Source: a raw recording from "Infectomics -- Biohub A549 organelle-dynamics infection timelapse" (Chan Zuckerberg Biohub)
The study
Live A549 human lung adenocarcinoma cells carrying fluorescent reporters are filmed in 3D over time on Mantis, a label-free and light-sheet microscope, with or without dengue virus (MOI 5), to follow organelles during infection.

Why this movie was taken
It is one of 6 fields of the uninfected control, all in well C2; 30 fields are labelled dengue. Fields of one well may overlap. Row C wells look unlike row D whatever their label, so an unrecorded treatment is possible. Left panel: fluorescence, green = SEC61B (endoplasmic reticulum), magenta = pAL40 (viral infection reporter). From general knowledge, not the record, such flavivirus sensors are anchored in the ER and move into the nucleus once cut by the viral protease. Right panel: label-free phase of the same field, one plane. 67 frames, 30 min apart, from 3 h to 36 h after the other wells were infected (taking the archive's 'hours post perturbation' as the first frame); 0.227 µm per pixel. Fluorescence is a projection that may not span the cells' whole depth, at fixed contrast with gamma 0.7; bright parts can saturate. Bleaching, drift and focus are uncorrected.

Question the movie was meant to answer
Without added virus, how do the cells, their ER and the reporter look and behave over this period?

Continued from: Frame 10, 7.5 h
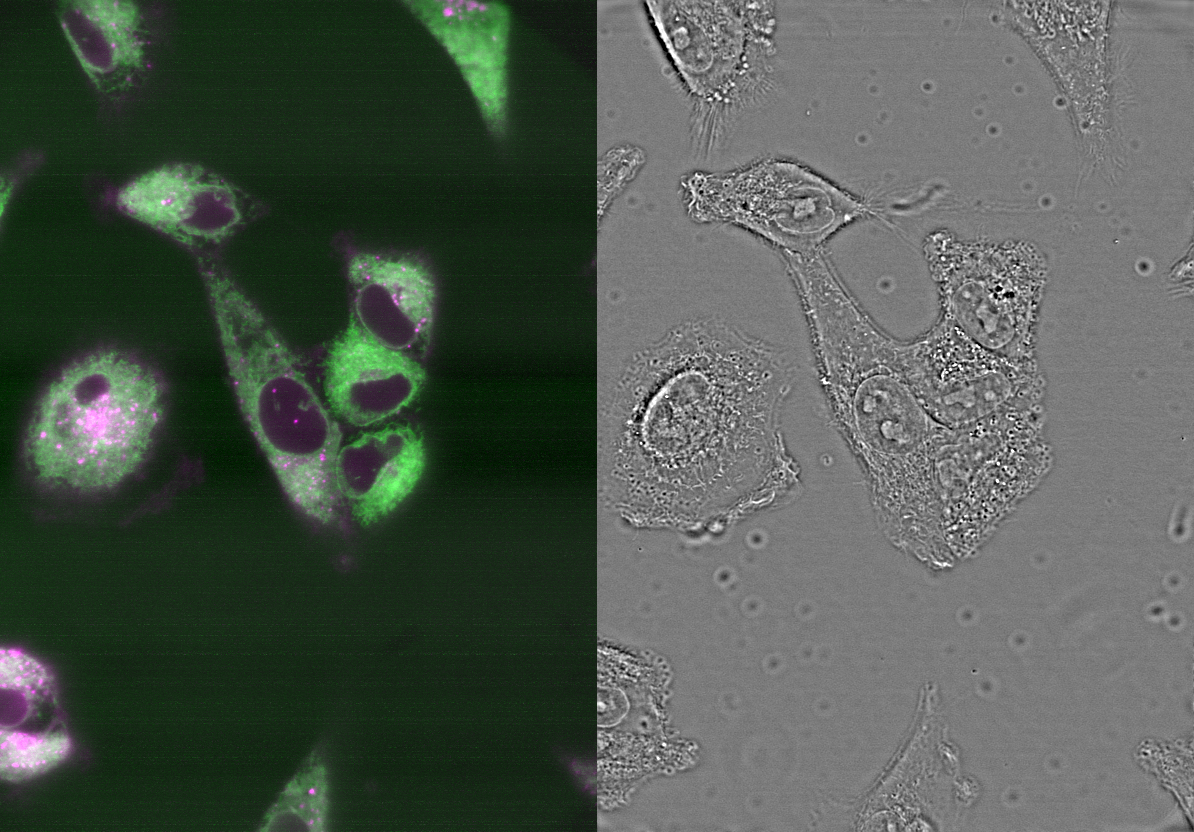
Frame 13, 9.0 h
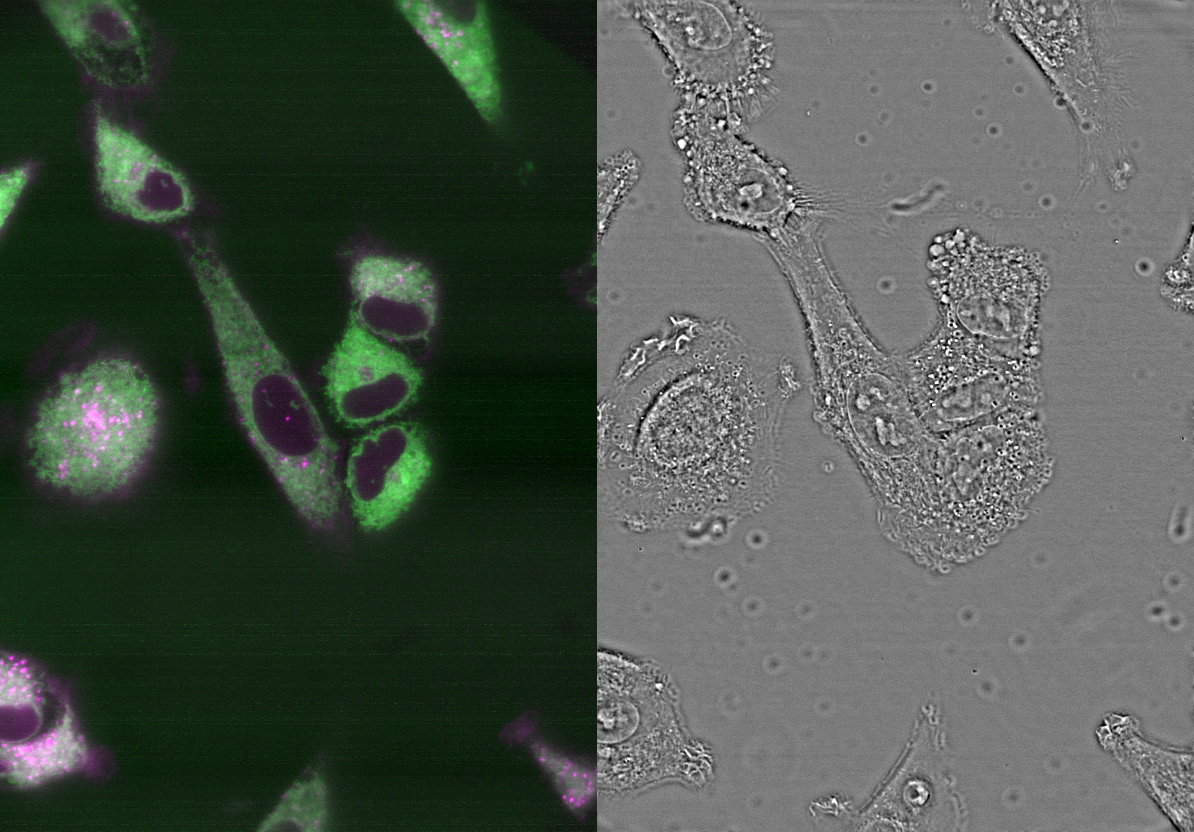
The migrating cell has turned toward the neighbour ahead and met it. It first contracted into a compact, blebbing body, then pushed a ruffled arm forward, and SEC61B followed as a taper. The neighbour, which had pulled back by 7.5 h, re-extended, and in phase their beaded margins now touch, so any contact inhibition was brief. Behind, the migrating cell still touches the spindle-shaped cell, whose process has lengthened and narrowed, perhaps stretched by traction.

A small ER-poor, faintly reporter-positive zone sits beside the nucleus in this cell, on its leading side, and in both daughters, away from their shared boundary. It is probably the centrosome-Golgi region.

The round cell's nucleus-like gap vanished from fluorescence while phase kept the nuclear outline, favouring a nuclear tip leaving the imaged depth. Its reporter puncta spread outward, and ruffling switched to the opposite side. The SEC61B patches in the spindle-shaped cell's nucleus persist, and nuclear reporter signal shows no clear rise.

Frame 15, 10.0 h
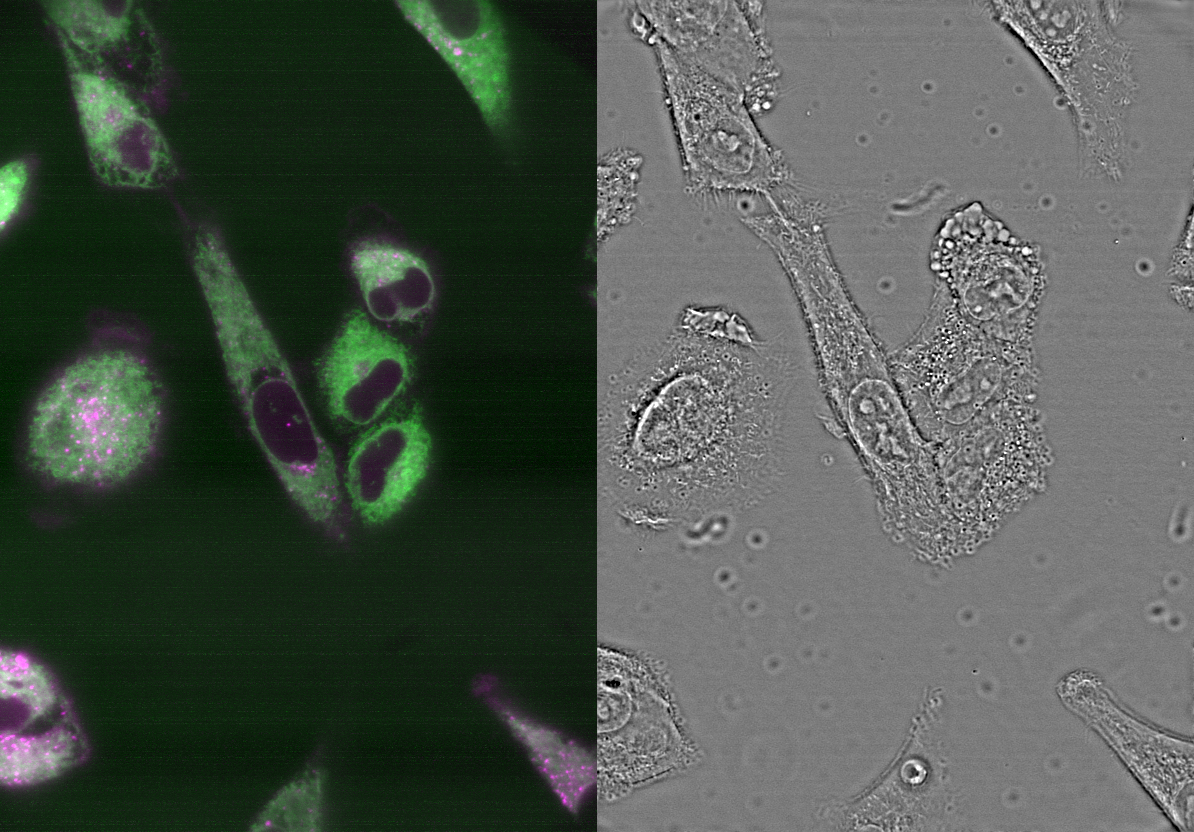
The migrating cell has broadened its contact with the neighbour ahead and flattened against it. The beaded, blebbing margins where they first met have largely given way to a long shared edge, and compact ER toward the cell's rear has opened into coarse polygonal meshes. Flattening probably gives tubules room to spread. The spindle-shaped cell remains linked to its rear by a thin strand with reporter but little SEC61B, as ER ends farther back, consistent with a stretched, mostly ER-free tether.

At the opposite pole of the spindle-shaped cell's nucleus, scattered reporter puncta gathered by 9.5 h and now form a tight arc. These are probably lysosomes or Golgi-related vesicles converging, perhaps by microtubule transport.

In the blebbing cell bordering the daughters, the oval nucleus became notched, then two-lobed, with SEC61B in the cleft. No chromosome condensation or cell rounding appeared, so deep envelope folding is likelier than division. Nuclear reporter signal shows no clear rise.

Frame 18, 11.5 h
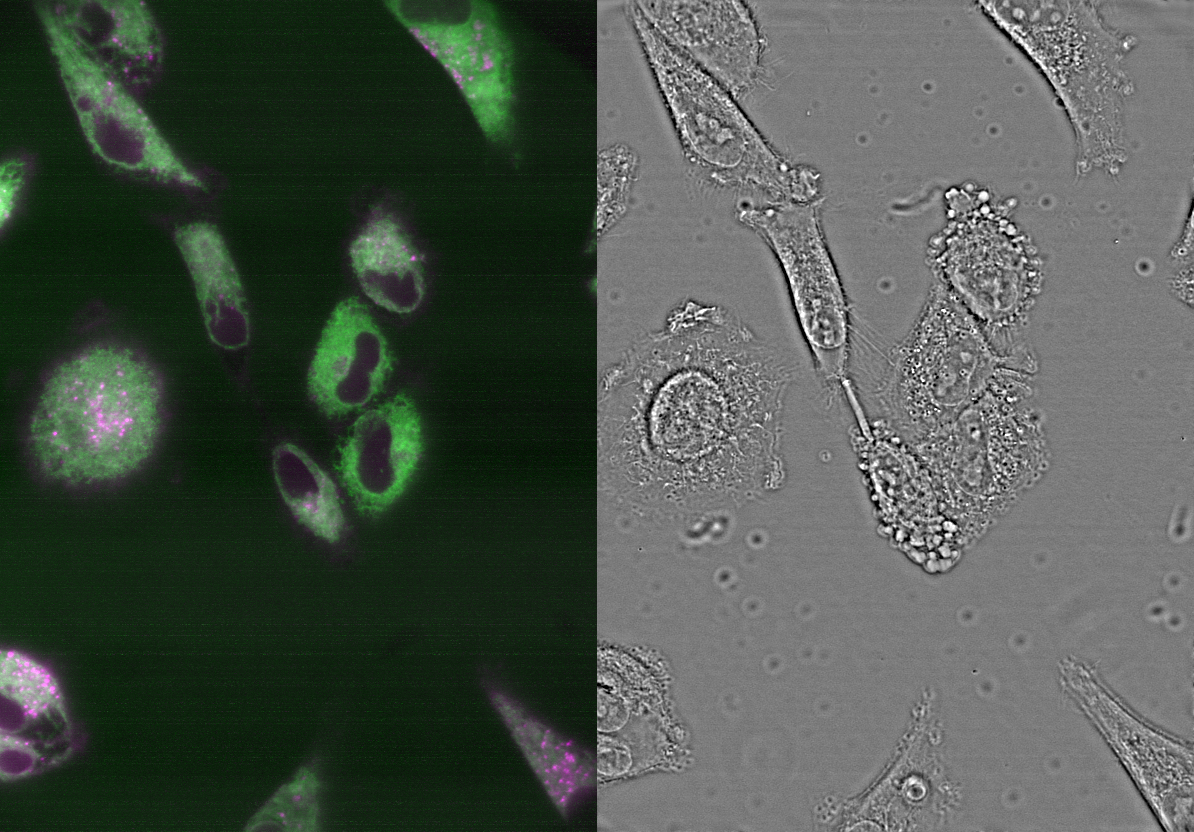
The spindle-shaped cell has divided, moving from a spread interphase form to two nucleated daughters within about 1.5 h. By 10.5 h it had shortened into a smooth teardrop, leaving retraction fibres as its tether to the migrating cell parted. Its clear SEC61B nuclear rim was gone, replaced by an irregular ER-free area, consistent with envelope breakdown around condensed chromosomes. By 11 h a narrow neck joined two bodies. Now each daughter has a SEC61B-rimmed nucleus, and phase shows a thin bridge between them, probably containing the midbody.

Both inherited ER and massed it away from the sister, as in the first division. In the lower daughter, reporter puncta shifted from the bridge side to the ER side while its surface blebbed; the upper re-extended toward the migrating cell and regained contact.

Weak reporter signal appeared to leave the mitotic chromosome area and return in the new nuclei, favouring a soluble pool over autofluorescence. The blebbing cell's two-lobed nucleus produced no division, supporting folding.

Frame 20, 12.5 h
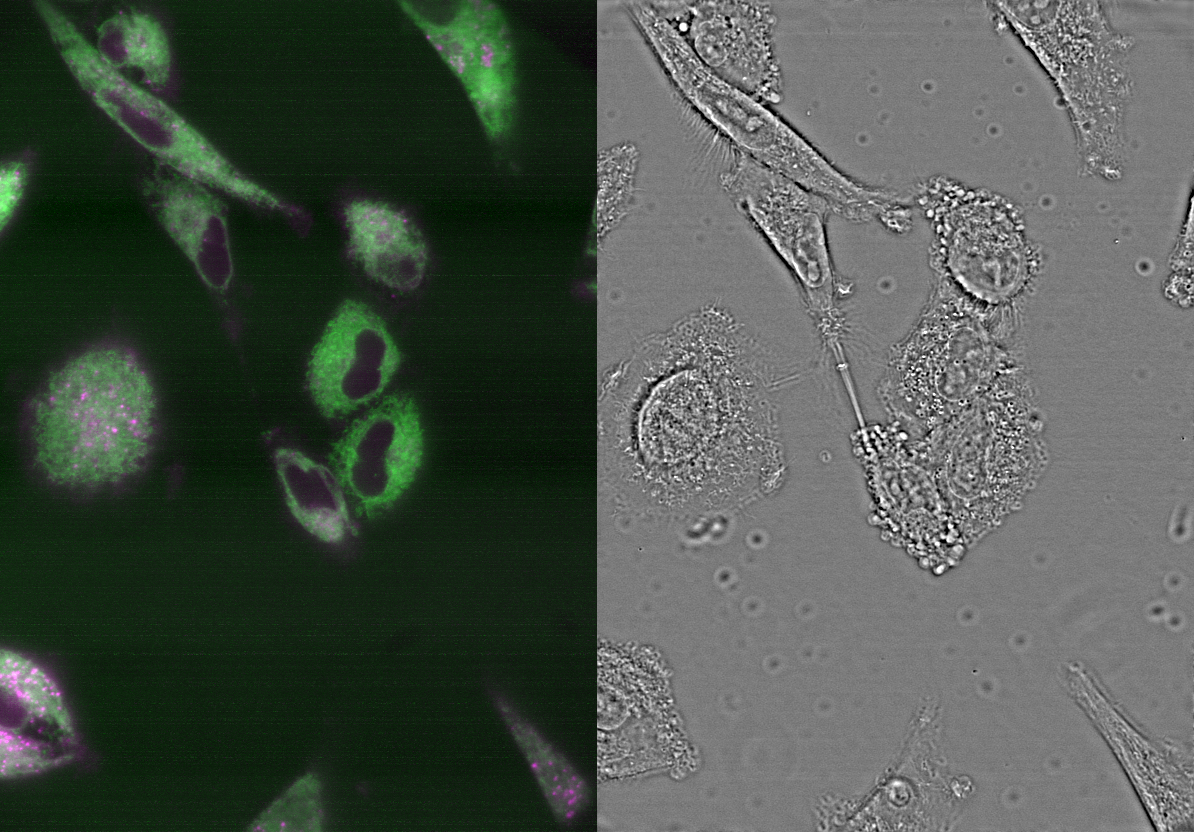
The neighbour ahead of the migrating cell has apparently divided. At 12 h it was suddenly a small body crowded with blebs, its ER condensed and its nuclear rim gone. By 12.5 h a small nucleus had re-formed with ER massed to one side, beside a dark cleft holding a refractile dot, possibly a midbody. The sister would lie at the field's edge, so the reading rests on the sequence, which matches the first division.

The migrating cell has reversed direction, pushing a long arm past the upper spindle-cell daughter toward the blebbing cell beside the first daughters. The arm ends in a ruffle rich in reporter but poor in SEC61B, with a taper of ER close behind. Its nucleus narrowed from oval to elongated, probably squeezed as the cell stretched.

The upper spindle-cell daughter flattened along the migrating cell, and its lobed nucleus lengthened and smoothed. The bridge to its sister has been drawn out but persists about an hour after the nuclei re-formed, so abscission, the final cut, is probably incomplete. The lower daughter is still blebbing, so the two are respreading at different rates. Nuclear reporter signal shows no rise.

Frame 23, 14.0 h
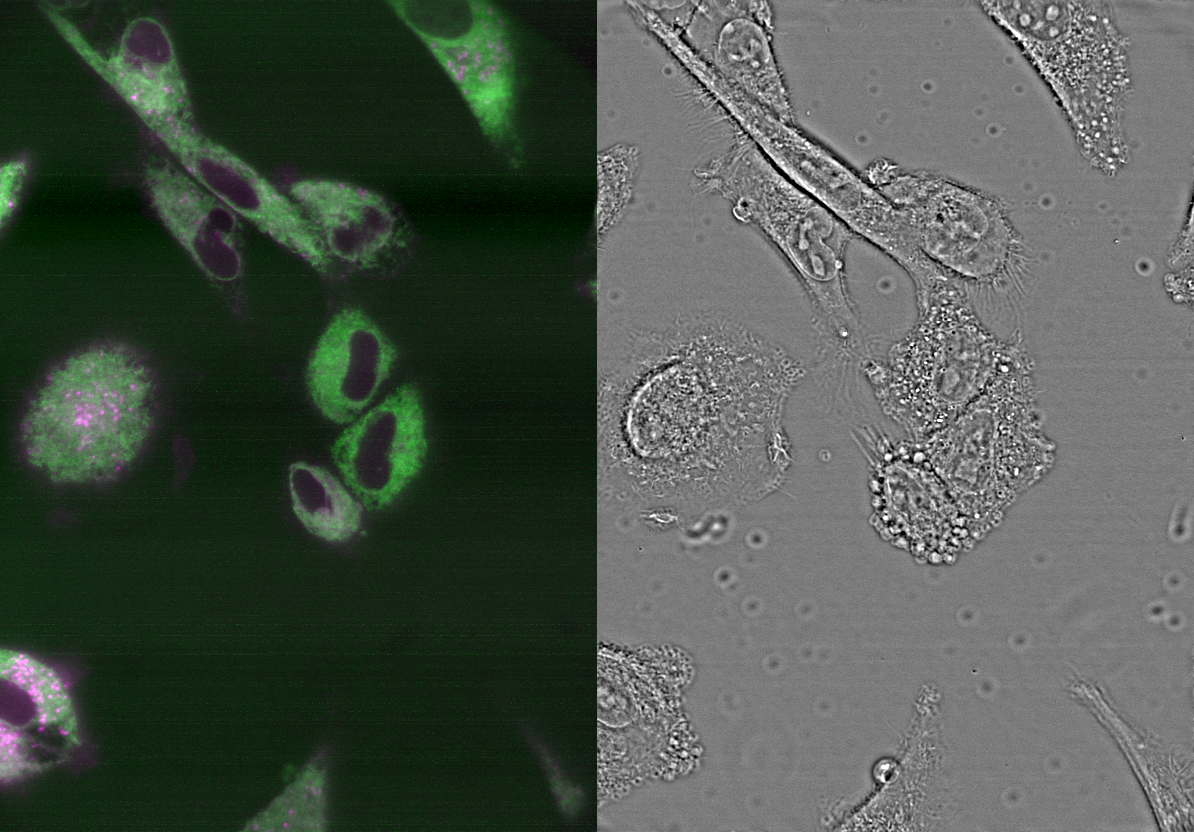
The migrating cell has completed its turn and met the blebbing cell. Its ruffled arm made contact by 13 h, ER filled the arm, and its nucleus then advanced while a long tail stayed stretched behind, as expected when front adhesions hold and contractility pulls the body forward. The blebbing cell relaxed at the same time: its surface blebs gave way to a thin, fibre-fringed margin and its compact ER opened into strands around a still-lobed nucleus. Contact may have promoted this spreading, but recovery could be spontaneous.

The neighbour's second daughter has come into view at the field's edge: by 13 h a rimmed nucleus lay beyond the dark cleft, which became a straight boundary as the nearer daughter flattened. This supports its division.

The spindle-cell daughters have lost their bridge. Only a stub remained on the lower daughter at 13 h, and none by 13.5 h, so abscission or mechanical rupture followed re-formation of the nuclei by well over an hour. The lower daughter stays compact and blebbing. Its sister's nucleus alternates between oval and deeply notched, indicating a pliable envelope. Nuclear reporter signal shows no clear rise.

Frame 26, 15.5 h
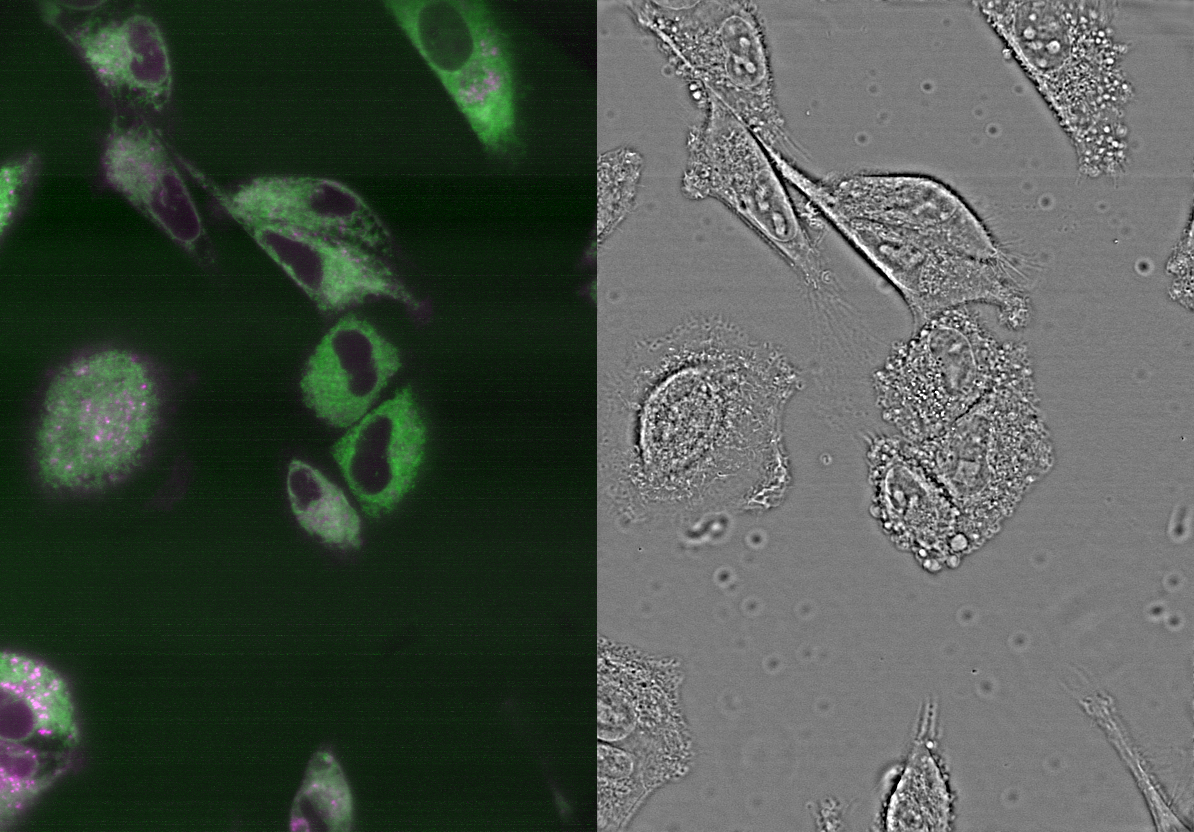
The migrating cell has pulled its body forward along the formerly blebbing cell. Its nucleus advanced and ER drained from the thinning tail, leaving a fine rear strand. At the front, ER split into tapering strands by 15 h; one now reaches behind a new ruffle carrying reporter but little SEC61B. The partner has continued to spread, and the two lie side by side. Its nucleus became less lobed but still changes shape.

The upper spindle-cell daughter shifted the opposite way, leaving retraction fibres. As it drew out, its lobed nucleus became long and smooth, consistent with cytoskeletal tension shaping a pliable envelope. Its sister still blebs, but less densely.

The cell at the field's lower edge has probably divided. It withdrew its process and rounded into a smooth, refractile dome by 14.5–15 h, leaving retraction fibres. At 15.5 h it is a compact teardrop with a small SEC61B-rimmed nucleus, and a second blebbing margin has appeared beside it. The cleavage itself lay outside the field, so contraction with migration remains possible. The reporter-rich cell at the side edge lies beside a second SEC61B-outlined nucleus, either a neighbour's or its own. Nuclear reporter signal shows no clear rise.

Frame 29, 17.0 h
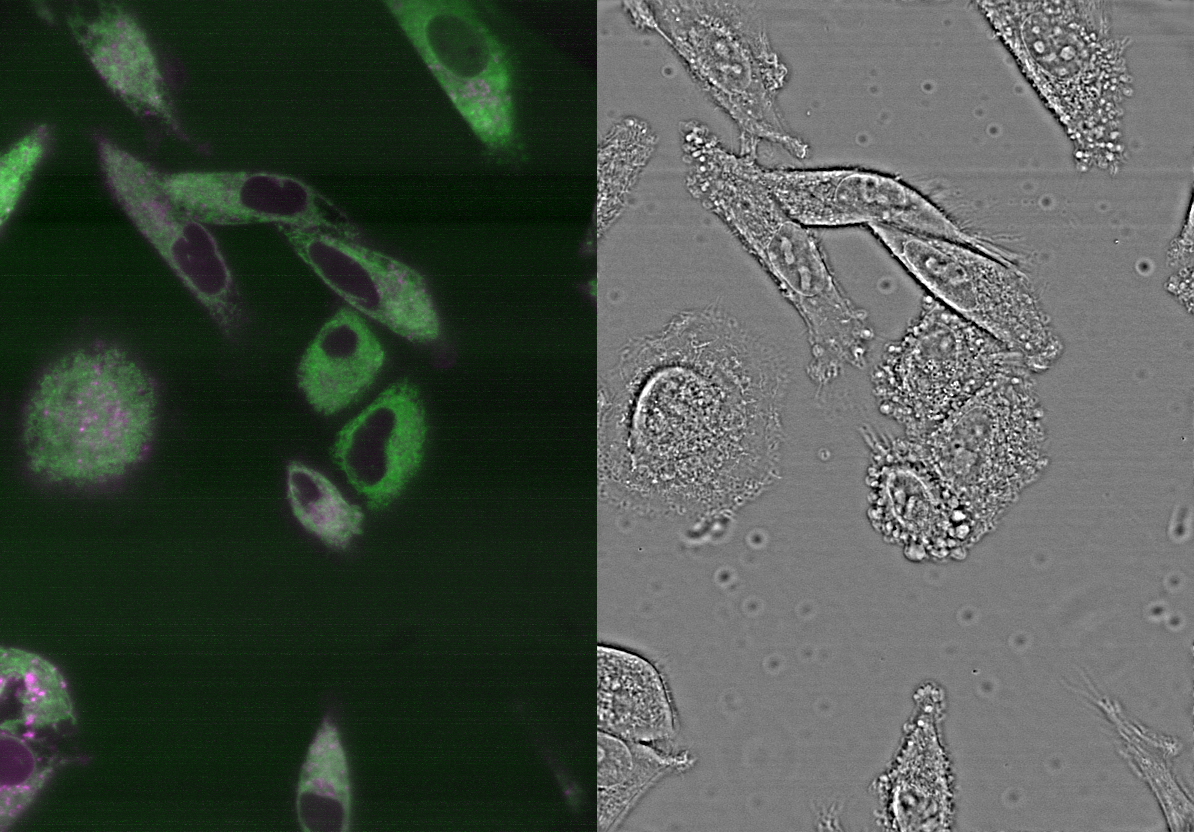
The two side-by-side cells have slid apart, turning a broad contact into a narrower, staggered one. The ER withdrew from the long rear strand by 16 h, and by 16.5 h the strand itself was gone, so its adhesion had released. Both cells became sleeker, their nuclei changing shape as they repolarised. The upper spindle-cell daughter reversed, spreading a ruffled lamella over the ground its retraction fibres had marked, with sparse ER tubules following. Its nucleus moved forward and became deeply notched.

The upper first daughter's nucleus shrank in fluorescence from two-lobed to a small disc, probably because it tilted or lifted partly out of the imaged depth as a neighbour pressed alongside.

The reporter-rich cell is probably entering mitosis. At 17 h its edge is smooth and refractile, its reporter puncta have clumped, and an irregular ER-free area has replaced its clear nuclear rim. A sharp phase boundary separates it from the second nucleus, which therefore belongs to a neighbour. The lower-edge cell now blebs all over around a nucleus that looks larger than at 15.5 h, as expected of a new daughter. Nuclear reporter elsewhere shows no clear rise.

